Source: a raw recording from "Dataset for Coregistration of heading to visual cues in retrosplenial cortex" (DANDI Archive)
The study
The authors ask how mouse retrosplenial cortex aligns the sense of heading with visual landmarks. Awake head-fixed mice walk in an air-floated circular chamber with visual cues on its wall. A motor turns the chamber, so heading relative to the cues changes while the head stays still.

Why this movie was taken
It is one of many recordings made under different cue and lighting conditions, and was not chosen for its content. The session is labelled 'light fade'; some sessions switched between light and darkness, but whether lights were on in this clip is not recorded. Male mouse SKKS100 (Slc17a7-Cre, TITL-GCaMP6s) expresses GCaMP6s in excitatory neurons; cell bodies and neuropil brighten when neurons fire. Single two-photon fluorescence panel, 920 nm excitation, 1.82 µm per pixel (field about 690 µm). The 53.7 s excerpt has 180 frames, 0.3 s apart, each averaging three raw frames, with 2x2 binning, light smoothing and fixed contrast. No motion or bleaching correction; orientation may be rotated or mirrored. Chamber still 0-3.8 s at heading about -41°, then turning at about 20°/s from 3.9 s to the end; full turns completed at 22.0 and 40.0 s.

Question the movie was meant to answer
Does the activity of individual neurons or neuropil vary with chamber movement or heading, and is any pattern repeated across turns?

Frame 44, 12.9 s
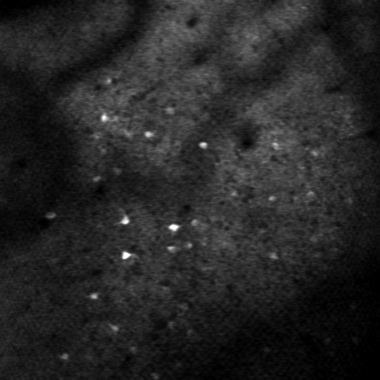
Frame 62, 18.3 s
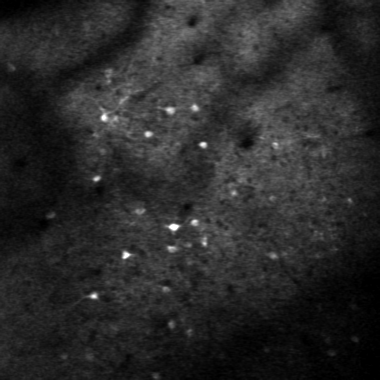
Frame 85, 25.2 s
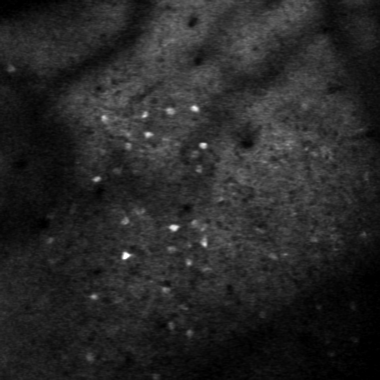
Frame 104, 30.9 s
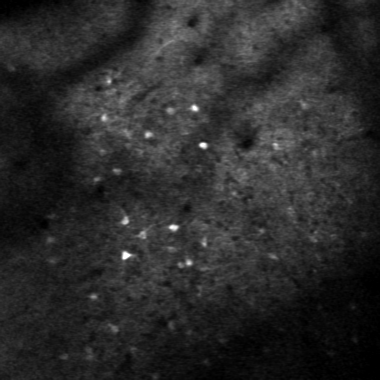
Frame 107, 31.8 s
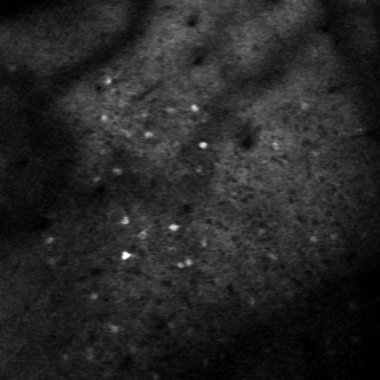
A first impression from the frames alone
One neuron fires about every half turn, at two roughly opposite headings. Seen: bouts with a short process near 12.6, 22.8, 30.9 and 39.3 s, and a faint one near 49.5 s. At 20°/s these are about 174, 16, 178, 346 and 190° past the start, so they alternate between two opposite headings. Known: the notes cite rat retrosplenial cells with two opposite preferred directions in rooms with mirrored cues, and this mouse was also recorded with identical cues on opposite walls. Inference: the cell may carry a two-fold, cue-bound heading signal. Against this, it is silent near the start heading around rotation onset, the last bout is about a fifth of earlier peaks, the bouts near the start heading are about 30° apart, and a spontaneous or arousal cycle of about 9 s gives the same times.

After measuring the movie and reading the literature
One neuron fires about twice per chamber turn
As a chamber turned around a head-fixed mouse, one brain cell lit up strongly on four of six passes through two opposite headings, which may be the landmark response already described in the source paper or just a slow rhythm that other cells share.

Retrosplenial cortex must tie an internal sense of heading to visible landmarks. If a scene looks alike from opposite directions, a landmark-driven neuron should fire twice per turn. The first reader saw one neuron do roughly this.

The observation holds for 1 cell of 192 in this movie. The soma rises to clear peaks at 12.6, 22.8, 31.2 and 39.3 s and to a small one at 49.5 s, at 173, 17, 185, 348 and 192° past the start. Of six passes through these two headings, four are strong, one is weak and the first gives nothing. Its surround is flat, drift is below a pixel, and fine processes light up with it. Averaging and binning cannot create such bouts, but an excerpt of 2.8 turns can make a rhythm look like tuning.

The tests that would decide the cause could not be run: another rotation speed, light against dark, a known cue layout, pupil and gait, or this cell in another recording. What could be run is mixed. The cell has the highest 180° flip score of the 192, under most analysis settings, and its repeatability is best at 180°. Corrected for 192 cells, p is 0.029 to 0.055 on flip score but about 0.4 on two-fold vector length. More seriously, 11 of 191 other cells share its timing at p<0.01, where about 2 are expected. The average of those other cells swells about every 9.2 s, close to the 9.0 s half turn. A cue passing twice per turn, an arousal or gait cycle, or a bump in the chamber would all do that.

The other movies do not settle it. The other light-fade clip of this mouse shows different somata, and the symmetric-cue clip is another field. Half-turn-repeating cells exceed chance in the first (25 of 241) but not in the second (8 of 202), and the test misses most loosely tuned cells.

The source paper already reports the class. With paired symmetric cues in light, many tuned retrosplenial cells have two peaks; landmark cells lose both in the dark and alignment cells keep one. The light-fade label fits that design, but the record states neither cues nor lights. Bidirectional retrosplenial cells are also known in rats.

Seen: repeated bouts near two opposite headings in one cell. Untested: the cause. A landmark-type response is the best single explanation at about 45%, and a shared slow rhythm is next at about 30%. Nothing new is left beyond one unconfirmed example.

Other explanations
1. A shared slow rhythm (arousal, gait or intrinsic) of about 9 s, about 30%. For: 11 of 191 other cells share the timing at p<0.01; population peak at 9.2 s; regular bouts; a renewal process with CV 0.15 matches the phase clustering 12% of the time; one speed only; first pass missed. Against: whole-field brightness peaks at about 2 s, not 9 s, r=0.04 with the cell; the population-mean correlation with the cell is only 0.23, p=0.09. A cue passing twice per turn could also produce shared timing, so this does not separate the two.
2. Chance pick from 192 cells, about 15%. For: corrected p 0.029-0.055 and 0.4. Against: own p 0.001-0.006 and stable flip rank.
3. Mechanical or touch events twice per turn, about 9%. For: floor and wall turn together (record), and shared timing fits. Against: nothing measured.
4. Imaging or processing artefact, about 1%. Averaging three raw frames, binning and smoothing blur over 0.3 s and about 2 px, and cannot make 9 s bouts in one soma with a flat annulus. Drift is sub-pixel. Display clipping affects bright peaks, not timing. The excerpt does matter: it holds only 2.8 turns, so it can make a rhythm look like tuning.

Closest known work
Nearest: PMC10082791 (opened, passages): same dataset, indicator, set-up and measure (flip score); it has many turns, light and dark, and many cells, where this clip has one cell and 2.8 turns. Nothing is left as new except an unidentified example.
PMC11399390 (opened, passages): rat RSC head-direction cells become bidirectional when a cue card is duplicated opposite; freely moving, tetrodes.
PMC9761682 (opened, passages): rat RSC directional cells take two-fold or four-fold symmetry from multi-compartment rooms; freely moving.
PMC6055052 (opened, passages): model of the bidirectional cells of Jacob et al. 2017; simulation.

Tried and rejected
My first draft said other cells share no 9 s cycle; that had not been tested and is wrong. Full-turn tuning of this cell: one-fold length 0.07, rejected. Excess of half-turn-repeating cells here: 14/192 at 180° against 13 at 200° and 12 at 120°, not shown. Shared preferred phase among the top two-fold cells: R=0.35, n=19, p about 0.10 here, and p about 0.02 in two other movies, unclear. Ad hoc rhythm score: 3 of 192 cells here reach the target's level, target included, at 9.3, 6.6 and 9.3 s, and 0-1 in each other movie, so strong rhythm is rare but not confined to the half turn. Matching the cell in rec_16005597: rejected. Neuropil and drift: rejected.

